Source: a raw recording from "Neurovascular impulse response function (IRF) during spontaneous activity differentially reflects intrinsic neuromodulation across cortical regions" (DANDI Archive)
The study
The authors image the dorsal cortex of awake, head-fixed mice with a wide-field microscope during spontaneous activity, and ask whether the coupling between neuronal activity and blood vessels depends on neuromodulation and arousal, and how it differs across cortical regions.

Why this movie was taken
It is one of many resting recordings, not chosen for what it shows. Female Thy1-jRGECO1a mouse, P119, no stimulus. One of two imaged hemispheres, front up, midline at left; single cells are not resolved. Panels, left to right: neuronal calcium (jRGECO1a dF/F, -3.4 to +9.9%); norepinephrine (GRAB-NE dF/F, -3.1 to +4.5%); total hemoglobin change (blood volume, -2.1 to +1.6 uM); deoxyhemoglobin change (-4.4 to +3.2 uM). Brighter means more; contrast differs between panels. Vessel outlines or dimming as vessels dilate in panels 1-2 can be artefacts. Processed change-from-baseline data, smoothed, two 10 Hz frames averaged (0.2 s per frame), 0 to 37.4 s; no motion or bleaching correction by the movie's makers. Black is outside the brain mask. Scale not recorded. Pupil diameter (fraction of eye diameter, run median 0.22) ranged from 0.18 to 0.31 in 1.5 s means, widest at about 16.5-18 s.

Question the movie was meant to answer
How do spontaneous calcium, norepinephrine and hemoglobin signals vary over time and across the cortex, and how do they relate to one another?

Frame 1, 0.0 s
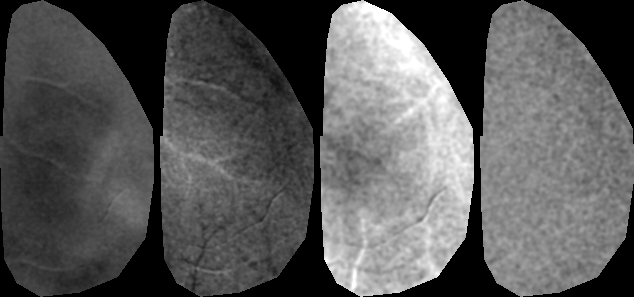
The dorsal cortex of this awake mouse is sitting between large events in a low-arousal moment, with raised blood volume but little concurrent neuronal or noradrenergic drive. Thy1-driven jRGECO1a reports pooled calcium in excitatory neurons, largely pyramidal cells and their processes. GRAB-NE reports norepinephrine released by locus coeruleus axons, which branch across the cortex and fire with arousal. From other work, active neurons and astrocytes relax arteriolar smooth muscle, so blood volume rises about a second later and inflowing oxygenated blood washes out deoxyhemoglobin, whereas norepinephrine can constrict the same vessels through alpha-adrenergic receptors. The recording tests how these two influences combine as arousal drifts, and whether regions differ.

At this moment calcium is about 1.5% below baseline in medial-central cortex and slightly above it laterally and posterolaterally, probably sensory territory. Norepinephrine is below baseline almost everywhere, least low in medial cortex at mid-length, and the pupil is narrow (0.18, below its run median of 0.22), which fits quiet locus coeruleus neurons; the sharp lines in the sensor signal follow vessels and need not be release. Total hemoglobin is above baseline along the anterolateral and lateral margin and in some posterior vessels, but lower in medial central cortex. Deoxyhemoglobin is nearly uniform and only slightly below baseline, so no strong washout accompanies the extra volume. The lateral blood may be left from activity before the movie, or reflect relaxed vessels under low norepinephrine; one frame cannot separate these.

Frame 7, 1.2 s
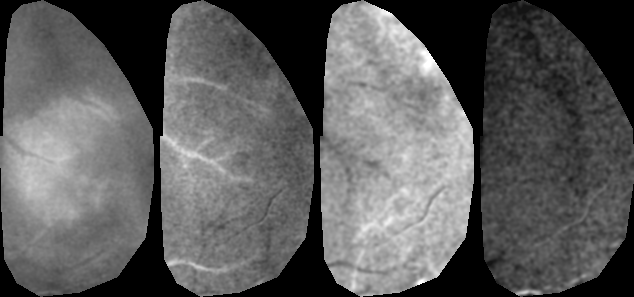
Excitatory neurons in medial-central cortex switch on together. Between 0.2 and 0.4 s jRGECO1a jumps by about 4% across a broad patch at mid-length, dips slightly, then strengthens near the midline through 1.2 s, while anterior cortex rises much less. A smaller posterolateral focus appears at 0.6 s and fades. The patch probably includes limb sensorimotor cortex. Vessel edges shift during its first second and whisker motion averages nearly twice its run median over the first 1.5 s, so the mouse has probably begun to move.

GRAB-NE rises within the same 0.2 s, by about 1.5%, then drifts up to baseline and evens out the low anterior and lateral cortex, as expected of widely branching locus coeruleus axons. Blood volume hardly changes at that step, so absorption does not explain it, although movement might. Blood volume falls along the anterolateral margin by 0.6 s, while the medial trough partly fills by 1.2 s. That could be early dilation over the active neurons and relaxation or mild constriction elsewhere, but both are tentative.

Deoxyhemoglobin drops almost everywhere within the last 0.2 s, too abruptly and uniformly for washout from one active patch, so a processing step is likely.

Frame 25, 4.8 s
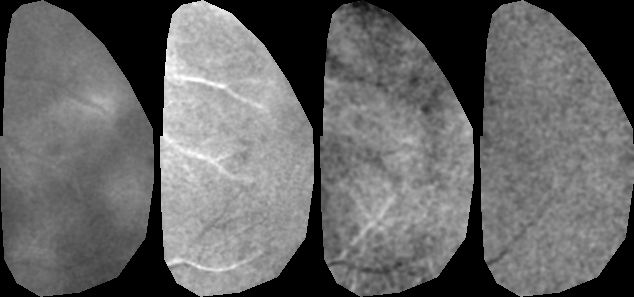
The active patch gains a local hyperemia while its neurons keep firing, and norepinephrine climbs only at the end. Excitatory neurons in medial-central cortex peak at 1.6-1.8 s, about 9% above baseline, and fall to roughly half by 2.4-3.0 s. They then stay 3-5% above baseline until a broad rise at 4.4 s that also recruits posterior cortex, and sink by 4.8 s, leaving a small anterolateral focus. Branching surface vessels over the patch, probably arterioles, fill from 2.2 s and are fullest at 3.2-3.6 s, matching sustained neurovascular dilation after a delay. The same branches darken in the GRAB-NE signal, as absorption by extra blood would cause.

Large veins lose deoxyhemoglobin from 1.6 to 4.0 s, most lastingly beside the patch, then approach baseline. This sustained venous pattern suggests the earlier drop was at least partly real washout, though its abrupt, uniform onset remains puzzling.

GRAB-NE creeps up anteriorly and anteromedially from about 2.6 s as blood volume there falls, then climbs across the hemisphere between 4.2 and 4.8 s while blood volume sinks widely. The pupil widens over the same interval, so real release is likely. Noradrenergic constriction could contribute, although reduced absorption also inflates the sensor signal.

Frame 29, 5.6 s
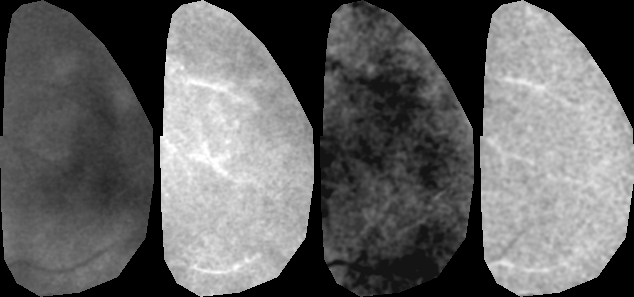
The cortex moves from the local hyperemia into a hemisphere-wide fall in blood volume and oxygenation at the top of a small arousal episode. Blood volume falls steadily, most deeply in anterior-central cortex and at the posterior margin. Deoxyhemoglobin, already recovering from its washout, crosses baseline at about 5.3 s, and all three transverse vessels, probably veins, stand out by 5.6 s, the anterior one most. Less blood that is nevertheless more deoxygenated implies that inflow has dropped relative to oxygen use. GRAB-NE peaks at 5.2-5.4 s, especially in medial-central cortex, and the pupil averages 0.26, which fits alpha-adrenergic constriction. Excitatory calcium also sinks across most of the cortex, however, so lost dilatory drive may contribute, and thinner blood volume inflates much of the GRAB-NE rise.

One neuronal event runs against this trend. A lateral population, probably whisker or other somatosensory cortex, glows weakly at 5.0 s, bursts at 5.4 s and is silent by 5.6 s. No local hyperemia has followed, though it is too early to expect one. A posterolateral branch, probably an arteriole, briefly keeps more blood than its surroundings at 5.2-5.4 s, before that burst could explain it, then fades.

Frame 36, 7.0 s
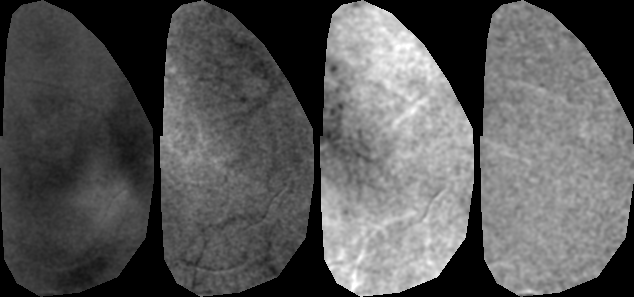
The cortex reverses from constriction to widespread dilation, largely without concurrent excitatory drive. From 6.0 s blood volume recovers anterolaterally and posteriorly, and by 6.8-7.0 s branching surface vessels there, probably arterioles, stand out as filled; medial cortex at mid-length stays blood-poor. Deoxyhemoglobin peaks around 6.0-6.4 s, most clearly in the transverse veins, then falls across the hemisphere by 7.0 s. This lag is expected if fresh oxygenated blood reaches the veins only after arterioles open.

Norepinephrine falls over the same period and stays highest in the medial region that refills least, so easing adrenergic constriction probably contributes. Dark vessels in GRAB-NE show that blood absorption exaggerates this mirror pattern, and spontaneous vasomotion or a blood-pressure change remains possible.

The lateral population that burst at 5.4 s drops far below baseline at 6.0-6.4 s, resembling a post-burst silent state. Its burst might aid lateral filling but cannot readily explain the widespread response. The weak posterolateral calcium focus at 7.0 s comes too late.

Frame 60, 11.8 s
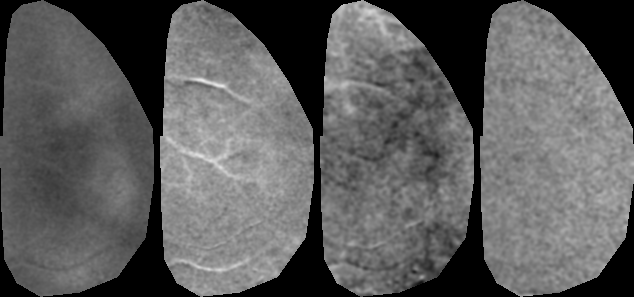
The cortical vessels swing between fuller and emptier states while two neuronal bursts pass with little local hyperemia. Widespread filling is lost by 7.8 s; total hemoglobin recovers patchily, is highest anteriorly at 10.2 s, and by 11.8 s falls across central and lateral cortex. GRAB-NE broadly mirrors it, low anteriorly at 10.2 s and higher across the hemisphere at 11.8 s. Noradrenergic constriction fits, but blood absorption would produce the same inverse pattern, so release is not established.

Anterolateral and lateral neurons fire at 9.0 s, then medial-central neurons, quiet until 10.2 s, burst at 10.4-10.8 s to nearly 4% above baseline. Their tissue has been blood-poor throughout, about 1 uM below baseline at 10.6 s, and it eases only to -0.5 uM by 11.2 s before sinking again. Dilation there is therefore weak, or masked by the wider fall. Lateral neurons remain mildly active at 11.0-11.8 s while nearby blood volume falls, so constriction may be overriding or preceding their dilation.

Deoxyhemoglobin rises briefly and uniformly at 7.8 s, too evenly for local oxygen use. It dips around 9.0 s and again from 10.4 s, as calcium rises, which is too prompt for washout alone, although the veins, darker than their surroundings by 11.4 s, suggest some is real. Paired vessel edges suggest movement.

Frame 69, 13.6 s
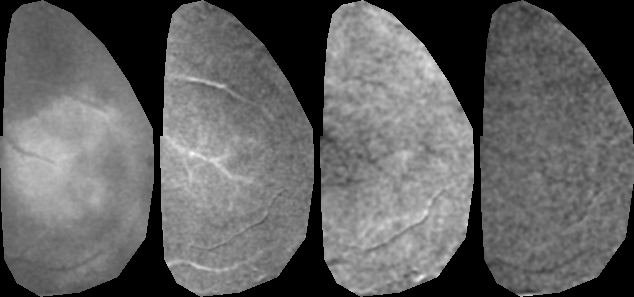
Excitatory neurons across medial-central and adjoining lateral cortex fire together after the vessels have already begun refilling, so this burst cannot have started the dilation. Blood volume rises from 12.4 s and peaks anterolaterally at 13.0 s, where branching surface vessels fill, while calcium there stays modest. GRAB-NE falls in the same region, so easing adrenergic constriction may contribute, although blood absorption would give the same inverse pattern.

Medial-central calcium rises weakly at 12.8 s, lapses at 13.0 s, then recruits strongly by 13.6 s, stopping sharply at quieter anterior cortex. A small posterolateral focus at 13.2 s is brief. The active medial area remains relatively blood-poor; its neurovascular response is probably still to come.

Deoxyhemoglobin rises at 12.4 s while central blood volume is low, then drops broadly by 13.6 s, most anteriorly. That order fits washout after refilling, but its uniformity leaves processing possible. Paired edges along the posterolateral vessel suggest tissue movement, perhaps accompanying behaviour.

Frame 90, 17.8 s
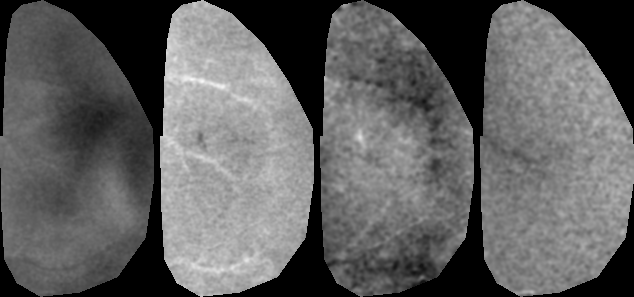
The cortex goes through an arousal episode in which constriction spreads widely while the most active region receives a local hyperemia. Excitatory neurons in medial-central cortex, probably limb sensorimotor, stay active and intensify to about 9% above baseline, with peak firing shifting from the patch's lateral edge at 15.6 s to its medial part at 16.4 s, and posterior cortex joining around 16.0 s. Calcium collapses by 17.2 s and is lowest just lateral to the patch by 17.8 s.

GRAB-NE surges from 14.8 s and peaks at 15.8 s, before the pupil is widest, supporting locus coeruleus activation. Its peak exceeds what the accompanying blood loss predicts, so absorption is not the whole story. Blood volume starts to fall anteriorly at 14.0-14.6 s, about when the sensor begins to rise, and is low anteriorly, medially and posteriorly by 15.8 s, even over active medial neurons, so adrenergic constriction may outweigh dilation there. Tissue over the lateral part of the patch is spared, and from 16.4 to 17.2 s branching vessels, probably arterioles, fill across the patch, roughly a second after peak firing. Elsewhere, norepinephrine-driven constriction has been proposed to steer blood toward active areas (PMC10371106).

Veins are poor in deoxyhemoglobin at 15.0 s. It rises broadly by 17.8 s but least medially, consistent with continuing washout there as flow falls elsewhere.

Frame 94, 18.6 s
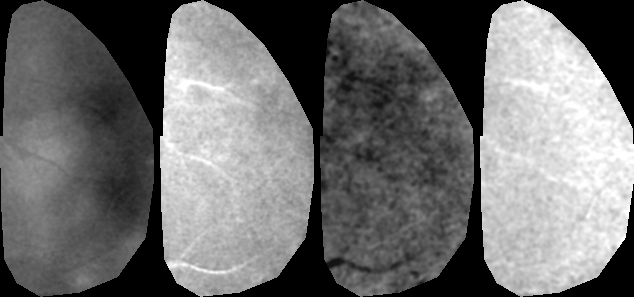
The cortex loses the local hyperemia and enters hemisphere-wide constriction, just as medial-central excitatory neurons fire again. Blood volume over the patch fades through 18.4 s and is low almost everywhere by 18.6 s. The small filled vessel there, which had darkened GRAB-NE by absorption, also disappears, consistent with arteriolar narrowing. Deoxyhemoglobin climbs throughout, most strongly laterally; the medial vein loses its washout and the anterior transverse vein stands out. Less but more deoxygenated blood implies that oxyhemoglobin and probably inflow have fallen, although movement or processing could exaggerate so broad and rapid a change.

GRAB-NE stays high, strengthening medially at 18.6 s, so lingering adrenergic tone probably contributes alongside the calcium collapse at 17.2 s.

Anterolateral neurons remain suppressed, while a brief far-lateral calcium focus at 18.2 s gives way to a low. The medial-central burst appears within 0.2 s at 18.6 s, too abrupt and local to be explained by thinning blood; any dilation it drives would come later.

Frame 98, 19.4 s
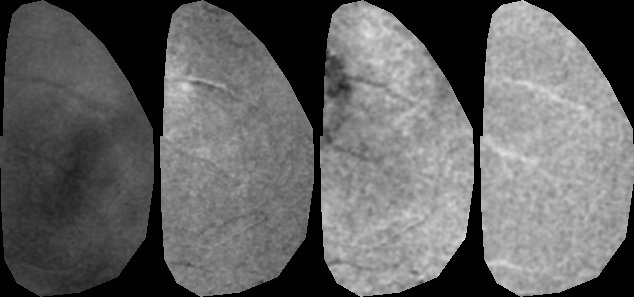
The cortex reverses from constriction to widespread refilling as the arousal episode subsides. Blood volume climbs from 18.8 s and is back to about baseline by 19.4 s, slightly above it laterally and anterolaterally. The medial-central burst at 18.6 s was already fading at 18.8 s and is gone by 19.2 s; it came too late, and was too local, to explain so broad a dilation.

GRAB-NE falls in parallel, after the pupil's widest period, so easing adrenergic constriction is a likely contributor. A small anteromedial territory stays blood-poor and keeps the highest GRAB-NE signal. Lingering local constriction fits, but less absorption there would give the same pattern.

Deoxyhemoglobin stays high in the three transverse veins through 19.2 s, then drops by 19.4 s, the delay expected as fresh blood reaches them.

Excitatory suppression is deepest laterally at 18.8-19.0 s and then lifts there, leaving central cortex, beside and over the neurons that had just fired, the most clearly suppressed by 19.4 s, perhaps a post-burst silent state.

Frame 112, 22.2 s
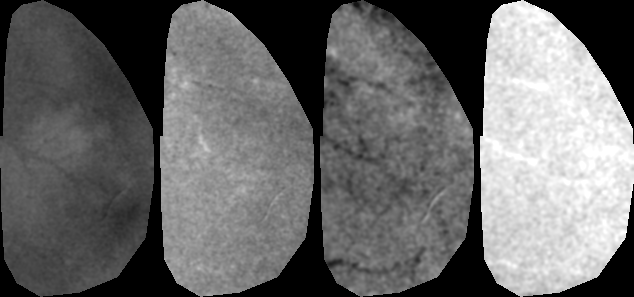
The cortex slips back from refilling into constriction and falling oxygenation, while excitatory activity moves through separate territories. Blood volume drops from 19.8-20.2 s, first anterolaterally and along the posterior margin, eases slightly at 21.2 s, and is low across most of the hemisphere by 21.8 s. Deoxyhemoglobin climbs steeply from 21.6 s, making the transverse veins stand out. Oxyhemoglobin must therefore have fallen, probably through reduced inflow, although so fast and uniform a rise may include processing effects.

Medial-central neurons fire at 20.2 s, yet no clear local hyperemia follows by 22.2 s: blood over them changes only with the rest of the hemisphere. GRAB-NE brightens briefly with that burst, most anteromedially where blood is lowest, then settles within 0.4 s, so a sustained noradrenergic surge is not evident; lingering tone, vasomotion or a blood-pressure change could drive the constriction. A small medial-central vessel empties and brightens GRAB-NE from 20.8 s, probably through reduced absorption.

Calcium foci appear anterolaterally at 20.8 s, posterolaterally at 21.2 s and laterally at 21.8 s over a suppressed centre. Anterolateral blood briefly recovers by 21.2 s near the first, perhaps through local dilation, although it starts rising in the same frame as the calcium.

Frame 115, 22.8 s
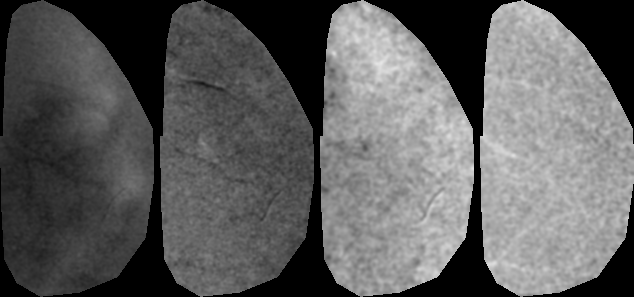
The cortex swings back from constriction to refilling within 0.6 s, again without the excitatory drive that could start it. Total hemoglobin rises first anteriorly at 22.4-22.6 s, then laterally by 22.8 s. Deoxyhemoglobin stays high through 22.4 s and falls broadly by 22.8 s, lingering in the transverse veins, as expected if fresh arterial blood reaches veins last.

Medial-central neurons lose their weak activity by 22.4 s and stay suppressed. Neurons along the lateral cortex, probably somatosensory territory, switch on only at 22.8 s, too late to have opened these vessels.

GRAB-NE falls as blood returns, so easing adrenergic tone may help. However, the transverse veins darken in that signal at 22.4-22.6 s as they refill, suggesting that absorption supplies part of the drop. A vasomotor or blood-pressure swing, like the reversal near 19 s, remains plausible. The small medial-central vessel still lags, giving no sign of a delayed response to the 20.2 s burst.

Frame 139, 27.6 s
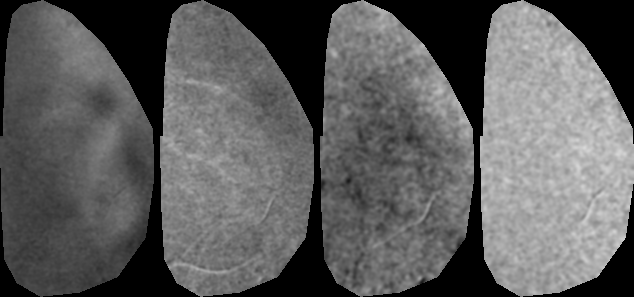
The cortical vessels swing through another constriction and partial refilling, then empty centrally again, while excitatory neurons fire on a separate schedule. Total hemoglobin falls by 24.4 s, recovers broadly by 26.0-26.4 s and drops again by 27.6 s. The roughly three-second spacing of refillings since about 19 s favours a vasomotor or blood-pressure rhythm over separate neuronal triggers. Deoxyhemoglobin climbs slowly from 23.8 s, peaks at about 25.6 s before volume has recovered, and the anterior transverse vein is washed out by 26.6-26.8 s, after refilling. The peak's uniformity and paired vessel edges at 24.4-25.4 s leave movement or processing possible.

Medial-central neurons fire modestly at 23.2-23.4 and 25.4 s; blood over them falls after the first, and after the second it refills only with the rest of the cortex. Lateral neurons, probably somatosensory, burst at 24.4 s and are deeply suppressed by 24.6-25.2 s, as after the 5.4 s burst. The refilling that follows is too widespread to be their local hyperemia.

At 27.6 s anterolateral cortex is less depleted than the blood-poor centre. Anterior calcium at 26.8-27.4 s could support this; GRAB-NE is lowest there and higher centrally, fitting weaker adrenergic constriction or simply more absorption.

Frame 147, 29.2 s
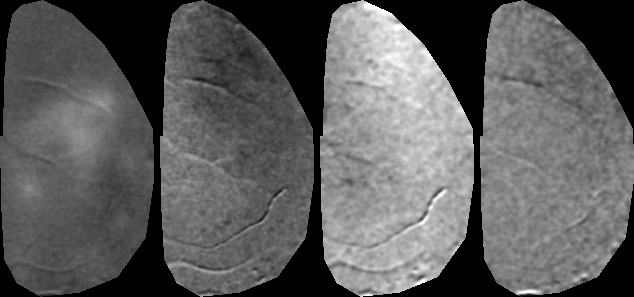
The cortex goes through another constriction-to-refilling swing, this time clearly starting anterolaterally, where neurons had just fired. Excitatory neurons along the anterolateral margin and in adjoining frontal cortex flare at 28.0 s. Blood volume there rises from 28.4 s to a maximum at 28.8 s, then filling spreads across most of the hemisphere by 29.2 s. The matching territory and the delay of under a second fit local neurovascular dilation added to the wider swing. Deoxyhemoglobin peaks at 28.2-28.4 s, most visibly in the transverse veins, then falls. The anterior vein is washed out by 29.0 s while the mid-length vein stays slightly raised, as expected if anterior inflow recovers first. Refilling about three seconds after that near 26 s further supports a vasomotor or blood-pressure rhythm.

Excitatory neurons are otherwise quiet at 28.4-28.6 s, with posterolateral cortex suppressed after its earlier activity. A strong central burst appears at 28.8 s and peaks at 29.0 s, too late to have opened these vessels. By 29.2 s it is fading, leaving a small posteromedial focus. Its onset accompanies stronger paired vessel edges, so movement is possible.

GRAB-NE falls most where blood rises, fitting easing adrenergic constriction or increased absorption.

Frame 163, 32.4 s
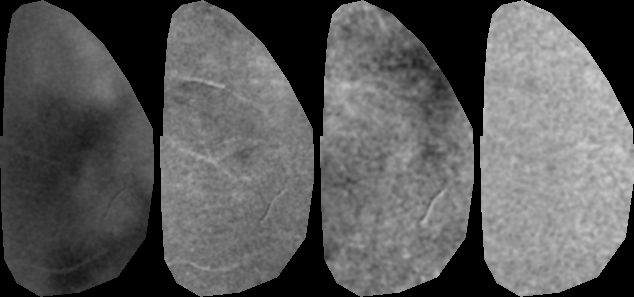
The cortex empties, refills and empties again, with one local hyperemia standing out. Excitatory neurons form a posterolateral focus at 30.0-30.2 s and an anterolateral one at 30.2-30.4 s, which follows a flare there at 29.4-29.6 s. While blood volume falls broadly by 30.8 s, the tissue over the anterolateral focus stays fuller, and by 31.4 s a branching vessel there, probably an arteriole, is filled. The matching place and roughly one-second delay support neurovascular dilation superimposed on the wider refilling. The posterolateral focus produces no equally clear response, nor does a medial-central burst at 31.0 s stand out from the general refilling.

By 32.4 s blood volume is falling again, most deeply anterolaterally despite modest calcium there, while central neurons are strongly suppressed. GRAB-NE rises at 30.8 and 32.4 s as blood falls, which fits constriction or reduced absorption.

Refillings here peak about 2 s apart, at 29.6 and 31.4 s, closer than the earlier three seconds, so the rhythm is irregular. It is also faster than arteriolar vasomotion, about 0.1 Hz elsewhere (PMC12096159), which favours pressure changes or movement. Deoxyhemoglobin rises with each emptying almost uniformly, without prominent veins, so a global processing component is likely too.

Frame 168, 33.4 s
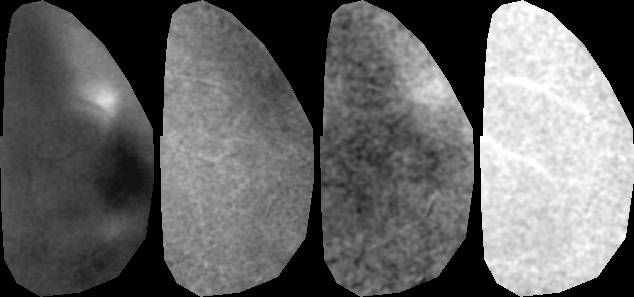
Anterolateral excitatory neurons drive a local hyperemia while most of the hemisphere stays constricted. Their calcium focus sharpens at 32.6 s, strengthens through 33.0 s, eases, then flares at 33.4 s. Blood volume over it bottoms out at 32.8 s, begins to rise at 33.0 s and is clearly raised by 33.4 s, while the rest of the hemisphere remains about 1 uM below baseline. The matching place and short delay fit neurovascular dilation driven by the first burst; the last flare is too recent. GRAB-NE dips over the same area, so weaker adrenergic tone could help, but added blood absorption is enough to explain it.

Just behind the focus, lateral neurons are deeply suppressed at 32.8 and 33.4 s, when the focus is strong, perhaps through surround inhibition or separate up and down states.

Deoxyhemoglobin climbs everywhere throughout, with no washout yet over the hyperemia. Unlike the previous trough, the transverse veins now stand out, so real venous deoxygenation from reduced inflow probably adds to any global processing component.

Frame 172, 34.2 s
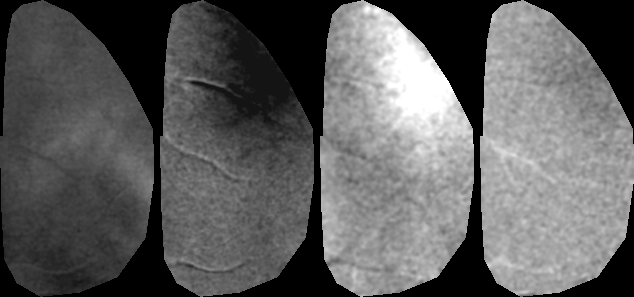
The anterolateral hyperemia swells and begins to wash out deoxyhemoglobin, although the neurons that probably triggered it have gone quiet. Their calcium focus disappears by 33.6 s, while blood volume climbs steadily through 34.2 s, extending frontally along the strip of raised calcium seen at 33.4 s. A lag of about a second fits neurovascular dilation summing the 32.8 and 33.4 s bursts.

Deoxyhemoglobin stays high through 33.8 s, then falls everywhere, lowest anterolaterally. The anterior transverse vein loses its excess while the mid-length vein keeps some, as expected if fresh blood drains first from the hyperemic territory. The wider fall accompanies modest refilling elsewhere.

Excitatory neurons in central cortex fire at 33.6-33.8 s and fade, too late to explain the anterolateral response; their own is not yet evident. GRAB-NE collapses with almost the same outline as the blood, so absorption probably dominates, though reduced constriction could help. Paired vessel edges from 33.6 s suggest movement.

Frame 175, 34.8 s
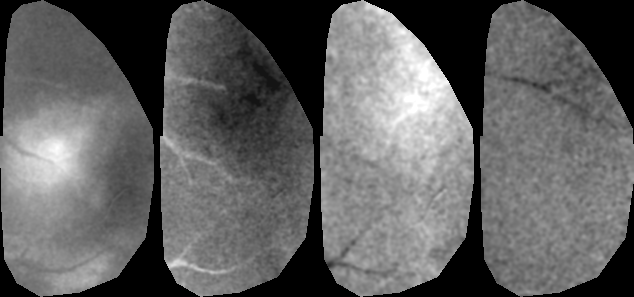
Medial-central excitatory neurons recruit into a strong burst while the older anterolateral hyperemia drains and begins to fade. A small calcium focus at the front of this territory at 34.4 s gives way to broad medial activation at 34.6 s and an intense burst at 34.8 s, when posterior cortex also activates. Lateral cortex stays quiet, so this is regional recruitment, probably limb sensorimotor. Shifting edges along the posterolateral vessel at 34.4-34.6 s allow for accompanying movement. Central tissue already fills by 34.6 s, beyond the general refilling and about 0.8 s after the neurons there fired at 33.6-33.8 s; no hyperemia matches the new burst yet, as expected so early.

The anterior transverse vein turns poor in deoxyhemoglobin from 34.4 s while the mid-length vein is still raised, and by 34.8 s the washout extends laterally toward the hyperemic area. This strengthens the idea that the vein drains that oxygen-rich inflow; the uniform background drop at 34.8 s may be partly processing.

GRAB-NE partly recovers anterolaterally as blood recedes, and the posterior vein brightens in that signal as it loses hemoglobin. Both favour changing absorption over a clear new norepinephrine release.

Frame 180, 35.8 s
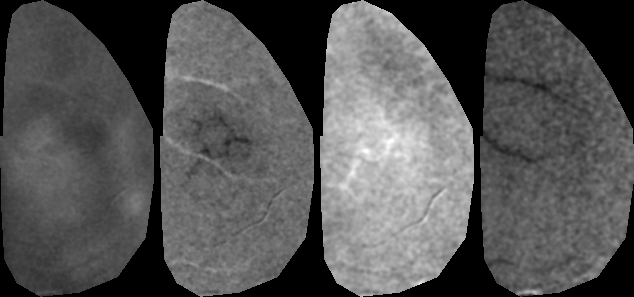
The medial-central burst now gets its hyperemia, about a second after the neurons fired. Excitatory calcium peaks at 35.0 s, drops steeply by 35.4 s and is nearly gone by 35.8 s. Branching vessels over the patch and its lateral edge, probably arterioles, fill at 35.6 s and stand out by 35.8 s. The same branches darken GRAB-NE, so blood absorption explains that pattern better than local norepinephrine loss. The mid-length transverse vein becomes poor in deoxyhemoglobin over the same interval, suggesting it drains this patch; so prompt a washout may include flow recruited by the 33.6-33.8 s activity, which had already filled the lateral part of the patch. The wider deoxyhemoglobin fall could again be partly processing.

The anterolateral hyperemia is still strong along the margin at 35.0 s and subsides by 35.6 s.

Activity also appears posterolaterally at 35.0 s, then far laterally at 35.2 s, possibly auditory cortex, where a weak focus remains. Neurons just lateral to the burst become suppressed from 35.4 s, consistent with surround inhibition or a down state.

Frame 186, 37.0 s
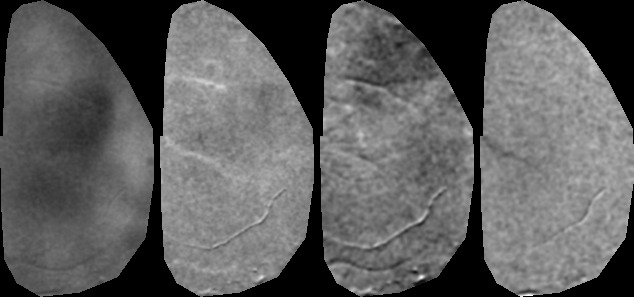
The medial-central hyperemia drains into a wider constriction, even though the neurons beneath it fire again. Excitatory calcium returns there at 36.0-36.2 s and is gone by 36.6 s, yet the branching vessels, probably arterioles, fade through 36.4-36.8 s, with only a small filled remnant at 37.0 s. The second burst, weaker than the first, may have slowed the emptying, but it adds no clear new dilation about a second later.

Blood volume falls first anteriorly from 36.0 s, then laterally. GRAB-NE rises modestly anteriorly, which fits constriction or reduced absorption; its dark central branches disappear as those vessels empty.

The anterior transverse vein loses its washout by 36.4-36.6 s, while the mid-length vein keeps it through 36.8 s, strengthening the idea that it drains the medial patch. The uniform deoxyhemoglobin rise may again be partly processing.

Lateral neurons, probably somatosensory or auditory, burst at 36.8 s beside deepening central suppression. Strong vessel edges at 37.0 s suggest movement.

